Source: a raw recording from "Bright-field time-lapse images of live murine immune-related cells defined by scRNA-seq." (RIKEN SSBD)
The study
The depositors filmed single live mouse cells in bright field (Nikon Ti2-E, 20x objective), then isolated each with an automated cell picker and profiled it by single-cell RNA sequencing, which gave the cell its type. One set covers three cell lines (T cell, leukemia, hematopoietic progenitor); the other covers primary peripheral blood mononuclear cells (CD4+ T, CD8+ T and B cells).

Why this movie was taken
It is one of many recordings in the primary blood set, which pairs each cell's images with its sequencing-defined type. It was not chosen for any event and may be uneventful. It shows one primary CD8+ T cell; no treatment, stimulus or control is recorded, and medium, temperature and substrate are unknown. Greyscale is transmitted light in one focal plane; brightness is optical contrast and depends on focus, not a reporter. There are 30 frames, 1 min apart, 0 to 29 min. The field is a 32 x 32 µm crop, enlarged 4x (0.08 µm per pixel as shown; originally 0.32 µm), with fixed contrast and no frames dropped or averaged. The crop appears to be re-centred on the cell (inferred), so travel across the dish cannot be read.

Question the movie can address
What do the cell's outline, size and optical texture look like over 29 min, and do they change?

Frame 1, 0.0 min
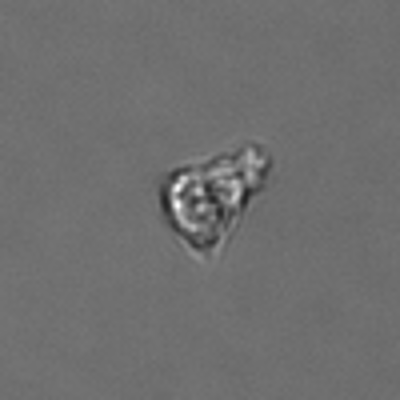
This is a single mouse CD8+ T cell from blood, a type assigned later by sequencing rather than from its shape. In resting lymphocytes generally, a large nucleus fills most of the cell, leaving a thin rim of cytoplasm with mitochondria and a few other organelles. Beneath the membrane lies an actin-myosin cortex. When its tension is even the cell stays round; when actin pushes out at one side and myosin contracts at another, the cell polarises, with a leading edge and often a rear knob called a uropod. Such cells use this to crawl and scan other cells for antigen. Here, with no recorded stimulus, the movie asks only whether outline, size and texture hold steady over 29 min.

At the start the cell is not a resting sphere. Its body is about 7 µm across, tapers at one end, and carries a lobed projection 2–3 µm wide joined at a shoulder, so the cortex is probably under uneven tension. The projection could be a uropod, a ruffling front, a bleb or adherent debris, and one frame cannot decide. The coarse interior probably combines nuclear folds, chromatin and organelles, but without a label I cannot assign them. Nor does the irregular outline alone show whether the cell is migrating, activated or stressed.

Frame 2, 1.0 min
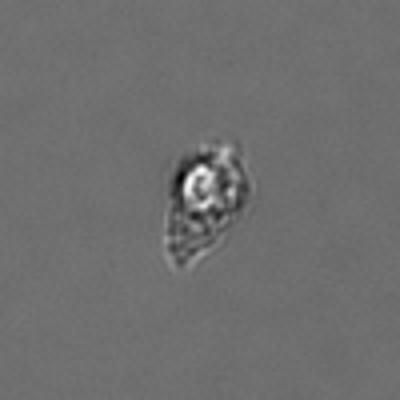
The T cell is actively remodelling its cortex, having shifted its asymmetry to the opposite end within a minute. The tapered end has become a flatter, low-contrast wedge about 4–5 µm long. Meanwhile the lobed projection has shrunk to a small knob against the body, so one end's gain roughly cancels the other's loss and the cell stays about 10–11 µm from end to end. Actin polymerisation probably drives the wedge outward while myosin contraction draws in the lobe, a speed of change typical of crawling T cells in other studies.

The thickest part, probably the nucleus with crowded organelles around it, now sits in the rounded end as a compact, strongly refracting mass, leaving the wedge thin and finely granular. That arrangement would suit a spreading front with a uropod remnant behind it. However, the wedge could instead be a trailing tail, and the re-centred crop hides direction. Cell rotation or a focus shift may contribute. The lobe's rapid change makes passive debris less likely, but does not exclude it.

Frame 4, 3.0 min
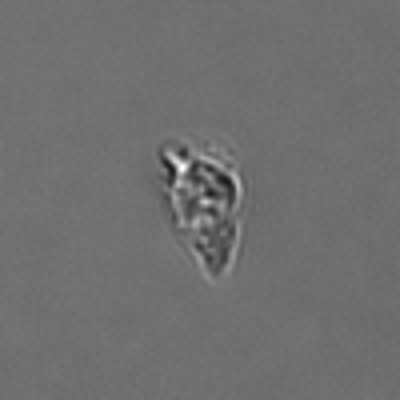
The T cell lengthens along its polarity axis, then shortens and turns. By 2 min it has stretched to about 13 µm on an unchanged axis, drawing a thin spike from the formerly rounded end. By 3 min it is about 11–12 µm long, its axis has swung by roughly 45°, and the end opposite the wedge has a broad, curved margin with a strongly refracting knob, 1–2 µm across, on the opposite shoulder from where the spike lay. The tapered wedge persists throughout, so most remodelling is at the other end. Actin-driven protrusion and myosin contraction probably alternate here, and the spike and knob could be retraction fibre and uropod, or short-lived exploratory protrusions; one-minute sampling cannot show whether one became the other.

The compact bright mass at 1 min disappeared as the cell lengthened, so I would now read it as lensing by a thick, rounded body rather than as the nucleus. The nucleus probably deforms as the body thins, though rolling or defocus could contribute. Shape change is established; net migration is not.

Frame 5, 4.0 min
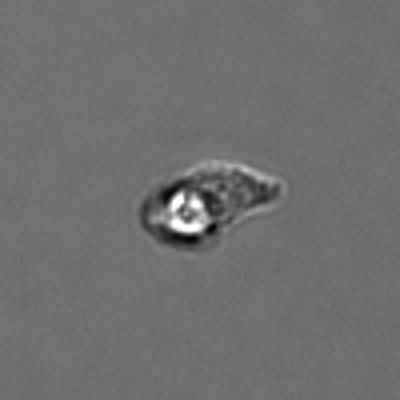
The T cell reorients further, its long axis now lying roughly at right angles to where it was a minute ago, while its length stays near 12 µm. Either the whole cell pivoted, perhaps around a local attachment, or the old wedge retracted and actin built a new protrusion at the side. One-minute sampling cannot separate these, and turning in crawling T cells can occur either way.

The body has also rounded up at one end, about 6 µm across, with the strongly refracting mass back inside it, while the thin, granular wedge tapers away opposite. The knob and broad margin are no longer distinguishable, probably absorbed as cortical myosin contracted that end. This resembles the 1 min form, supporting a reversible switch between flattened and rounded states, with thickness driving the lensing. Some of that brightness could still come from focus, and which end leads remains unknown.

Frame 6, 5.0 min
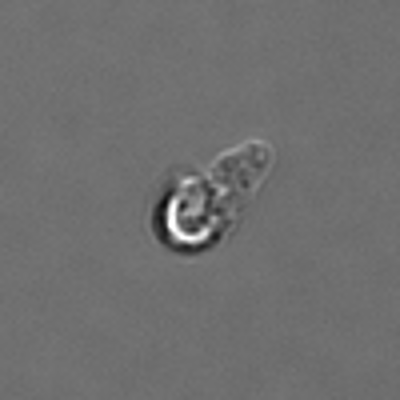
The T cell keeps the polarity it had a minute ago but separates its two halves more sharply. The rounded body, still about 6 µm across, now meets a thin lobe at a notch on one flank. The lobe swings about 30° and its pointed tip becomes blunt, roughly 2–3 µm wide, while total length stays near 12 µm. Actin growth at the tip probably broadens it, and cortical contraction could make the notch.

A blunt, widening tip favours an active protrusion over a passively dragged tail. Yet the lobe holds discrete granules, and in crawling T cells generally the leading lamella is organelle-poor, while mitochondria and vesicles collect behind the nucleus, often in the uropod. Granules also argue against a fresh bleb. Front and rear therefore stay unresolved.

The body's bright mass has become a crescent along its outer edge, exposing a coarse interior. That fits lensing by a curved surface, although a small focus change could do the same.

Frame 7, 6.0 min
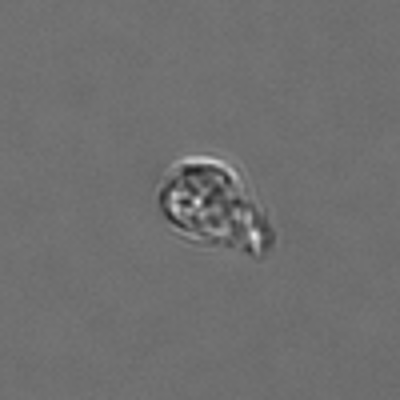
The T cell has given up its round-body-and-lobe form and become a flattened, hand-mirror shape, with a broad body about 6–7 µm across narrowing to a small knob. The thin lobe is gone, length falls to about 11 µm, and the long axis again turns roughly a right angle. Cytoplasm may have flowed into the lobe and widened it while myosin squeezed the old body down to the knob; equally, the lobe may have retracted and the whole cell pivoted.

The body has lost its strong lensing crescent, revealing a coarse interior of nucleus and organelles, while refraction concentrates in the knob. That suggests a thinner body and a thick, compact end, although focus could contribute. The broad margin plus knob recalls 3 min, so the cell may alternate between these two forms. In crawling T cells this layout usually means a spread front and a uropod, but without a visible travel direction that remains a guess.

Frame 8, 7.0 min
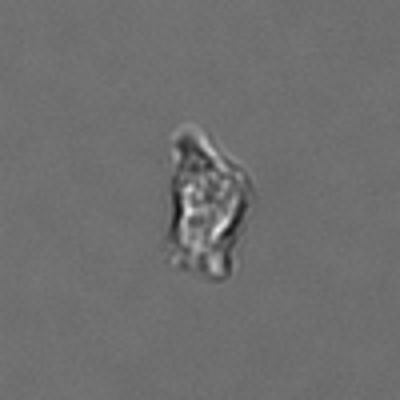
The T cell elongates again, drawing its broad body into a tapered column about 12–13 µm long and 6 µm wide. A new smooth-edged tip, about 2 µm across, extends from what was the broad margin, while the opposite end, where the knob was, becomes ragged, with one stout stub and one or two smaller ones. The axis turns by roughly 40–50°, so the two ends can probably be matched across the minute.

Actin assembly probably builds the tip, and its smooth, continuous margin would suit an advancing front. Dark granules reach almost to its end, however, so it is not the organelle-poor lamella expected of one. The ragged end could be a contracting uropod still held by several attachments. On outline alone this favours the broad margin as front and the knob as rear, but only weakly, since travel remains hidden and a whole-cell pivot is possible.

The straighter, strongly refracting flanks suggest myosin is squeezing the sides and the nucleus is lengthening with them, but neither is labelled.

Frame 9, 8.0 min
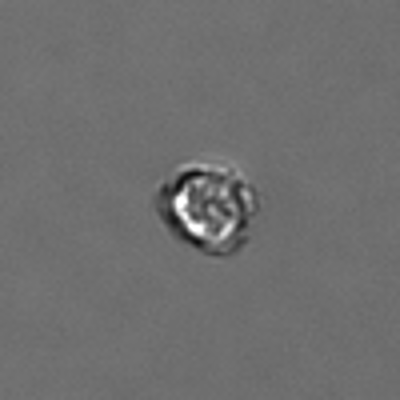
The T cell has lost its elongated polarity, drawing in both the smooth tip and the ragged end within a minute to become a compact, nearly round cell about 8 µm across. Myosin contraction around the whole cortex, together with release of the rear attachments, would pull in both ends. Thin marginal flaps, about 1 µm wide, now surround a 6 µm body on several sides, so actin is probably pushing weakly in competing directions rather than at one front. They could also be small blebs or folds of surplus membrane left by the collapse.

A strongly refracting rim returns along one side of the body, as expected if the same volume is now packed into a thicker cell, and further supports the link between rounding and lensing. Alternatively, the cell may have tipped upright and be seen end-on. Either way, the front and rear I favoured at 7 min cannot be followed through this rounding. Rounding could be a pause before repolarising or a sign of stress; this frame cannot tell which.

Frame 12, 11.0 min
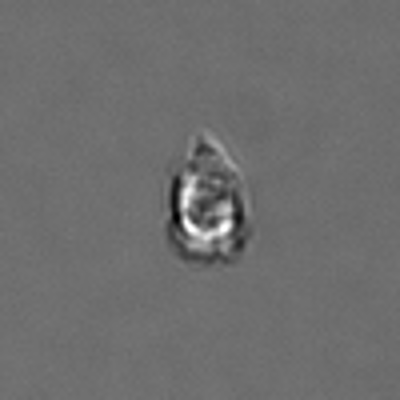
The T cell rounds further, then repolarises within a minute, so the rounding at 8 min was a reversible pause rather than lasting collapse. At 9 min it has absorbed its flaps into a smoother oval, about 6.5 by 8 µm, as an evenly tensioned cortex would. By 10 min it is a spindle about 12 µm long with granular projections at both ends, probably where actin growth overcame cortical tension. By 11 min one end is a pointed cone and the other a broad, scalloped rim 1–2 µm deep, with length falling to about 10.5 µm.

The rim could be a ruffling front with the cone as tail, or the cone could lead; hidden travel leaves this open. The oval lacked the strong lensing that returned around the body at 11 min, so my link between rounding and lensing was too simple: flattening or focus must also matter. The oval's dark cleft might be a nuclear fold, but is unlabelled.

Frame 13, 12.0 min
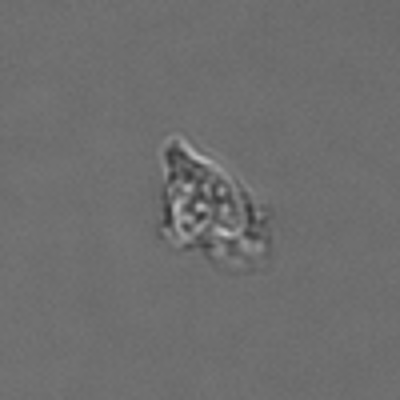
The T cell keeps the polarity it had at 11 min but flattens and extends its scalloped end unevenly. The pointed cone persists while the rim grows mainly at one corner into a thin, faint flap about 5 µm wide and 2–3 µm deep, with only a small stub left at the other corner. Length rises to about 12–13 µm and the axis tilts about 25°. Actin is probably assembling faster at that corner, which would steer the cell if this is the front; a thin, broad flap suits a ruffling lamella better than a contracting uropod. Still, blebs or membrane left during retraction remain possible, and travel is hidden.

The body widens to about 7 µm and loses its strong lensing, as expected if it spreads and thins, though focus may contribute. It now shows many granules and a notch facing the flap, dividing it into two lobes. The notch could be an indented nucleus or a cortical fold; without a label I cannot say which.

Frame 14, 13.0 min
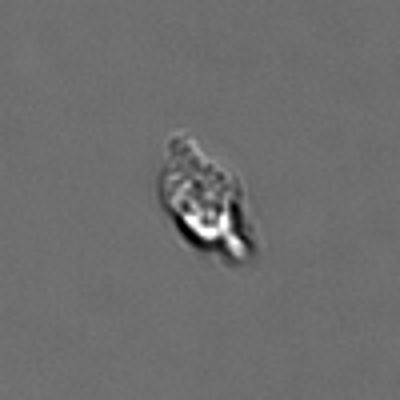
The T cell keeps its long axis and its length of about 12 µm but redistributes its thickness, gathering the scalloped end into a compact mass while the cone flattens. The broad, faint flap has gone. From the same corner a strongly refracting rod now projects, about 1–1.5 µm wide and 2–3 µm long, and a bright crescent edges the body at its base. Myosin has probably contracted this end, drawing the flap into a thick stalk, as in a uropod. Meanwhile the cone has become blunter and paler, as a thin sheet spreading on the substrate would.

This weakens my reading of the flap as a steering front: it was either a short-lived protrusion or loose membrane at the rear. The cone may now lead, by reversal or because it already did, but its granules are unusual for an organelle-poor lamella, and travel is hidden. Uniform defocus would not easily brighten only one end, although that end could have lifted off the substrate.

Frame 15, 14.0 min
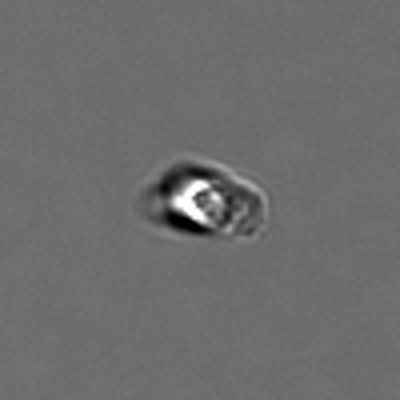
The T cell pulls in its rod and shortens from about 11–12 µm to roughly 9–10 µm while keeping a thick end and a thin end. Its thick-to-thin direction swings by about 120°. The whole cell may have pivoted, or the former cone may have contracted into the new thick body while actin spread the other end, which would need only about a 60° turn of the axis. One-minute sampling allows both.

The thin end is now a blunt lobe about 5 µm wide with a smooth, continuous margin, closer to a spreading lamella than the narrow, granular cone was. Opposite it, the body is strongly lensed, probably thickened by myosin contraction, with a faint, blurred extension of 1–2 µm beyond it. That could be the rod's remnant lifted off the substrate, as uropods often are, or a new flap; it could also be an optical fringe. The layout suits front and rear, but travel is hidden. The rounded, coarse-textured patch within the body, about 3 µm across, is too ambiguous to call the nucleus.

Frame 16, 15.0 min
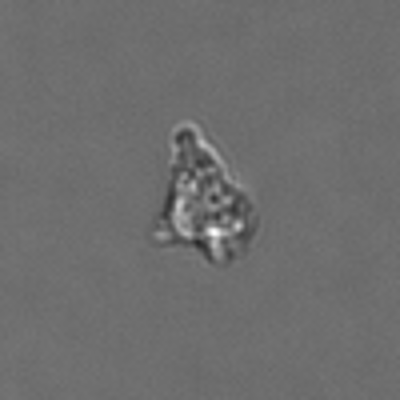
The T cell flattens and elongates again into a wedge about 11-12 µm long, returning to the form it took at 7 min: one smooth, narrow tip and one ragged end. Actin assembly probably drives the tip, about 2 µm across, which has a continuous margin and somewhat less granular texture than the body behind it. The broad opposite end, about 7 µm wide, carries a stout stub and a smaller side knob, perhaps uropod remnants or retraction fibres still held by attachments.

The long axis has turned by roughly 70°, so the blunt lobe I likened to a lamella at 14 min did not persist in that form. It may have narrowed as the cell pivoted, or retracted while a new tip grew from the flank. The tip now points within about 15–20° of where the cone lay at 13 min, with the stub near the side that held the rod. The 14 min form may therefore have been a brief tilt or contraction, after which the same polarity returned; the gap between frames cannot prove that identity.

Most of the strong lensing is gone and many granules now stand out, as expected if the body thins and spreads its organelles, though focus may contribute. Travel remains hidden.

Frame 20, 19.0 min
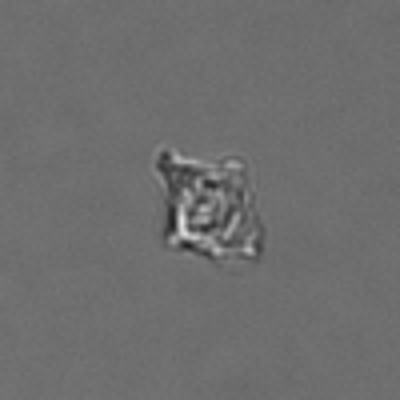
The T cell holds one polarity for about three minutes, then largely loses it. From 15 to 18 min a narrow, smooth tip, about 2 µm across, stays on roughly the same side, swinging some 45° at 17 min and back by 18 min, while the opposite end goes from a ragged lobe to short spikes to a smooth, strongly refracting bulb about 4 µm wide. Actin probably maintains the tip, and myosin may have squeezed cytoplasm, perhaps with nucleus, into the bulb; a uropod or large bleb would look similar. The polarity lasts longer than constant repolarisation would allow, provided it is the same tip throughout.

Between 18 and 19 min the cell shortens from a bent column about 13 µm end to end to a four-cornered form about 11–12 µm along its diagonal. The bulb is gone and only a small knob remains near the tip's position. Straight or slightly hollow sides between corners suggest a tense cortex pulling on several attachments, although adhesion is unlabelled. Less lensing and an interior crossed by ridges fit a flatter cell with a folded nucleus or wrinkled membrane, though focus may contribute.

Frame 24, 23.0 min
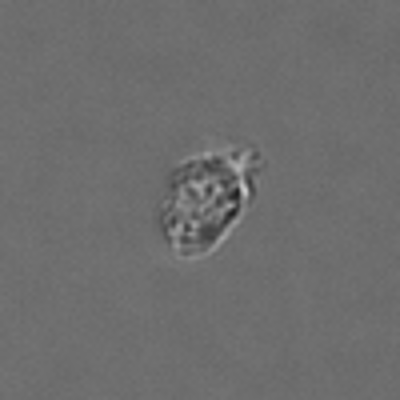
The T cell passes through another full cycle of polarity, collapse and repolarisation. By 20 min it has lost its corners and become an oval body about 11 µm long with a knob at one end, so any attachments holding the corners were brief. At 21 min the knob has been absorbed into a smooth, rounded end, while the opposite end is frayed into thin flaps.

Within the next minute the column becomes a nearly perfect disc, about 7 µm across. Cortical contraction probably pulls it into a sphere, though a cell tipped upright and seen end-on would look similar. Strong lensing along one side suits a thick cell, unlike the weakly lensed oval at 9 min.

By 23 min the cell is elongated again, about 10 µm, with a forked, ragged tuft opposite a smooth-edged end. Actin may be building the smooth end as a front while the tuft is a uropod or retraction fibres, but granules extend close to the smooth margin, so it is not clearly an organelle-poor lamella, and travel is hidden. A second recovery from rounding argues against lasting collapse.

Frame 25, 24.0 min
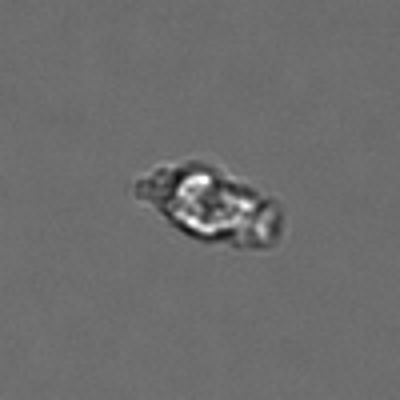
The T cell exchanges its single-ended shape for one with protrusions at both ends, lengthening from about 10 to 12 µm as its long axis turns by roughly 75°. Neither the smooth end nor the forked tuft at 23 min can be matched to the new ends, so the proposed front and rear are again lost. The cell may have pivoted, or it may have retracted those ends and grown new ones from its flanks.

A compact body, about 6–7 µm long, now carries a thin, lobed projection at one end and a broader lobe, 3–4 µm across, beyond a constriction at the other. Myosin may be squeezing the middle, thickening it and pushing cytoplasm outward, while actin extends the ends. The broader lobe could be a lamella, uropod or bleb.

Strong lensing returns along both body flanks even though the cell is longer, so it follows local thickness better than overall length. A focus shift could contribute.

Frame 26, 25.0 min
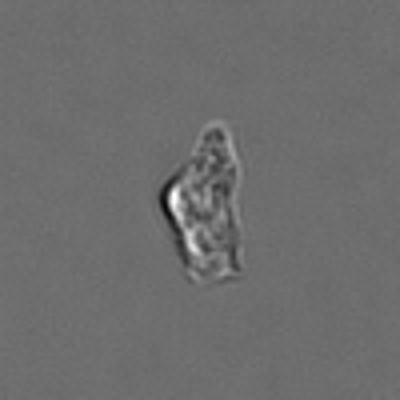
The T cell replaces its double-ended, constricted shape with a single tapered column about 13 µm long and 6 µm wide, its long axis turned by roughly 70°. The waist and both lobes are gone, so any squeeze on the middle has relaxed; the cell pivoted and spread, or drew in those ends and extended new ones from its flanks.

One end is now a smooth, rounded tip about 3 µm wide, probably built by actin. The other is a squared base about 4 µm wide with two pointed corners and a slightly hollow edge between them, as expected if myosin tension pulls against local attachments. This resembles 7 and 15 min and suits front and rear, but dark granules reach almost to the tip, unlike an organelle-poor lamella, and travel is hidden.

Strong lensing remains only along one angular flank, so the cell is probably thickest there and flatter elsewhere; uniform defocus would not easily spare one side, though tilt could.

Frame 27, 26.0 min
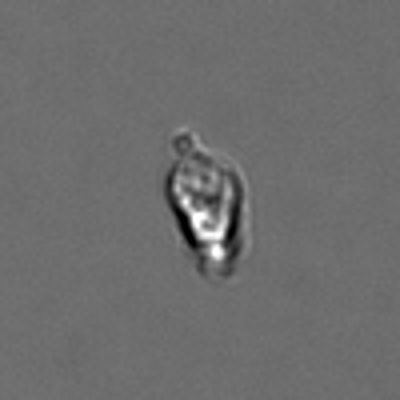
The T cell keeps its axis this time, tilting by only about 10-15°, so its ends can probably be matched across the minute, but it gathers its column into a compact, thick body. Length stays near 12-13 µm, while most of the cytoplasm now seems packed into a tapering body about 7 µm long and 6 µm wide. Myosin contraction along the flanks could do this. Strong lensing on both sides, steepest toward the narrow end, fits local thickening without shortening, although focus may contribute.

The smooth tip has shrunk to a round, off-axis knob about 2 µm across, which weakens my reading of it as an actin-built front. At the other end, the cornered base has become a pale, rounded lobe about 3 µm wide beyond a constriction, so any attachments at its corners were brief. The lobe could be a bleb, a new lamella or a uropod. The bright spot at its neck may be lensing by the pinched cytoplasm or a refractile organelle. The body with two end projections recalls 24 min; travel remains hidden.

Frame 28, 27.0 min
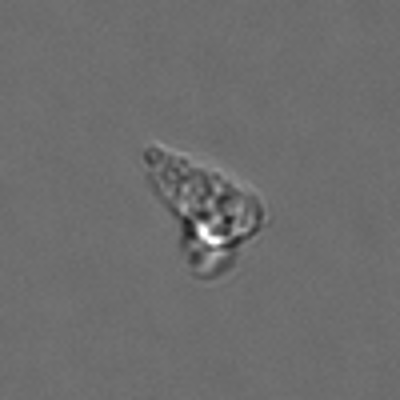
The T cell relaxes the compact body it had a minute ago and spreads it into a granular wedge, while keeping both of its ends. The round, ringed knob and the pale lobe can probably be matched across the minute: they stay about 11–12 µm apart at their outer edges, and the line joining them turns only about 15°. The knob now caps the wedge's narrow tip. The wedge itself leans 35–40° from the old body axis, because the body has bulged out beside the lobe into a new rounded shoulder. Cytoplasm, perhaps with the nucleus, may have flowed sideways as tension along the flanks fell, though the body could instead have hinged around an attachment near the lobe.

The lobe has widened from about 3 to 4 µm and stays pale apart from one dark spot, which suits an organelle-poor lamella or a bleb better than an organelle-rich uropod. Strong lensing survives only as a crescent where the body meets the lobe, suggesting a steep edge there and a thinner body elsewhere. The bright spot at the neck is no longer separate from this crescent, which favours lensing over an organelle without excluding one; focus may contribute.

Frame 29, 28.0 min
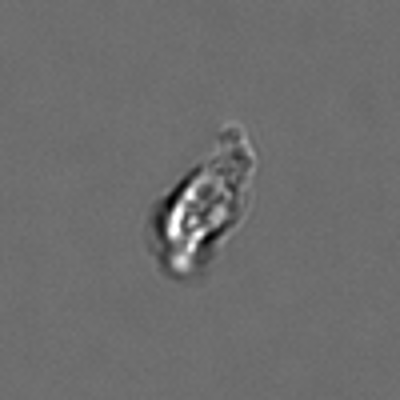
The T cell gathers its spread wedge back into a thick, narrow body, lengthening to about 13 µm. Myosin contraction along the flanks could squeeze the body to about 5-6 µm wide, which suits the two strongly lensed sides converging toward one end. The bulging shoulder is no longer distinct. The end-to-end line has turned by about 45–50° if the thin end is the old knobbed tip and the blurred end the old lobe; measured on the body alone the turn is nearer 65–80°. Either the cell pivoted near the pale lobe with both ends kept, or the knob retracted while cytoplasm and actin extended the shoulder into a new end.

That thin end is granular and irregular, with a blunt tip 2-3 µm wide whose rounded, pale-rimmed cap could be the knob less sharply seen. If so, one narrow end has lasted since at least 26 min. The opposite end is blurred around a bright spot, perhaps the old lobe lifted off the substrate. A raised, contracted end fits a uropod better than the lamella I considered at 27 min, though a bleb remains possible and travel is hidden.

A bright spot near this neck resembles the one at 26 min; repeated pinching could produce it, but a refractile organelle moving through focus is again possible.

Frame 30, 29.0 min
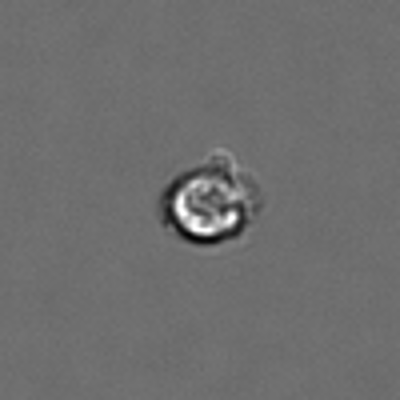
The T cell ends the movie by collapsing its 13 µm column into a compact, nearly round body 6.5-7 µm across within a minute, close to the size of the disc at 22 min. Myosin contraction around the cortex probably drew both ends in. The blurred end at 28 min may also have been lifting, so the cell could instead have tipped upright and be seen end-on. Strong lensing around most of the rim suits a thick body in either case.

Polarity is not wholly erased. A small knob about 2 µm wide and a fainter flap remain on the side where the thin end lay, and the body's bright rim is interrupted beside the flap. They could be remnants of that end, new actin-driven protrusions or blebs where the cortex is weaker.

This is the third marked rounding, after 8-9 and 22 min. The first two reversed, but recovery from this one is not filmed. Over 29 min, outline, length and texture all change repeatedly, while travel, activation and stress remain undetermined.

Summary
A T cell sets its shape through a balance between actin, which pushes the membrane outward, and the actin-myosin cortex, which pulls it in. In T cells generally, uneven tension creates a front and rear for crawling and scanning, while even tension rounds the cell. Neither protein is labelled, so the mechanism here is inferred.

This CD8+ T cell was already asymmetric at 0 min and remodelled throughout. It alternated between tapered or hand-mirror forms (6, 7, 15 min), forms with a thick end and a thin end (13, 14 min) and double-ended forms (24, 26 min), turning its axis by 40-90° in about half of the one-minute steps. Some layouts lasted longer: a cone from 11 to 13 min, a narrow tip from 15 to 18 min, and a knobbed narrow end with a pale lobe opposite at 26-27 min, possibly to 28 min. The cell rounded at 8-9 and 22 min and was elongated again a minute later; it rounded again at 29 min, when filming ended. Polarity beyond a few minutes, net travel, activation and stress were not established.

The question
The movie answers clearly that outline and optical texture change, and partly how size changes. The outline runs from a lobed body (0 min) through hand-mirror (6 min), rod-bearing (13 min) and double-ended (24 min) forms to a near-disc (22, 29 min). Length varies from about 7-8 µm when round to about 13 µm when stretched, and projected area from roughly 40 to 63 µm², with no steady trend. One focal plane cannot show whether volume changed. Texture shifts between granular, weakly lensed interiors (6, 12, 15 min) and strongly refracting rims or ends (13, 24, 29 min). Contrast strength does not follow projected area or length from frame to frame, so overall spreading does not explain it. Local thickness may, but focus and tilt are not excluded.

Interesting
1. The cell rounds and recovers repeatedly (8-10, 22-23 min). This could be a polarity reset by cortical contraction, or tipping upright. A round outline is certain, its cause is not, and three events cannot show a rhythm. Another CD8+ T cell from the same plate also rounded and re-elongated several times, so this is not unique to one cell. In other work, spontaneous pauses of crawling T cells coincide with calcium signals [PMC5747518], one possible trigger. Longer three-dimensional imaging with labelled F-actin, myosin and calcium, with and without a myosin inhibitor, would separate these.

2. Polarity is brief, with layouts lasting two to three minutes at most with any confidence. The cell may lack a stable cue or firm adhesion, or it may be searching. Unstimulated naive mouse CD8+ T cells are described as roughly circular, elongating with chemokine [PMC13503823], and a CD8+ and a CD4+ cell from other recordings here stayed round. This cell may therefore differ in cue, adhesion or activation and memory state. I am moderately sure of the brevity, since pivoting can mimic reorientation. Imaging every few seconds in uncropped fields, on ICAM-1 or with chemokine, would test this; the cell's own transcriptome, compared with those of quieter cells, could suggest an activation or memory link.

3. Granules often reach the narrow ends (7, 25 min), while a faint, thin flap can lie opposite (12 min). The narrow end may therefore be an organelle-carrying rear rather than a lamella; in naive mouse CD8+ T cells endo-lysosomes gather at the uropod [PMC13503823]. Confidence is low. Labelled mitochondria, nucleus and a uropod marker, tracked with travel direction, would decide.

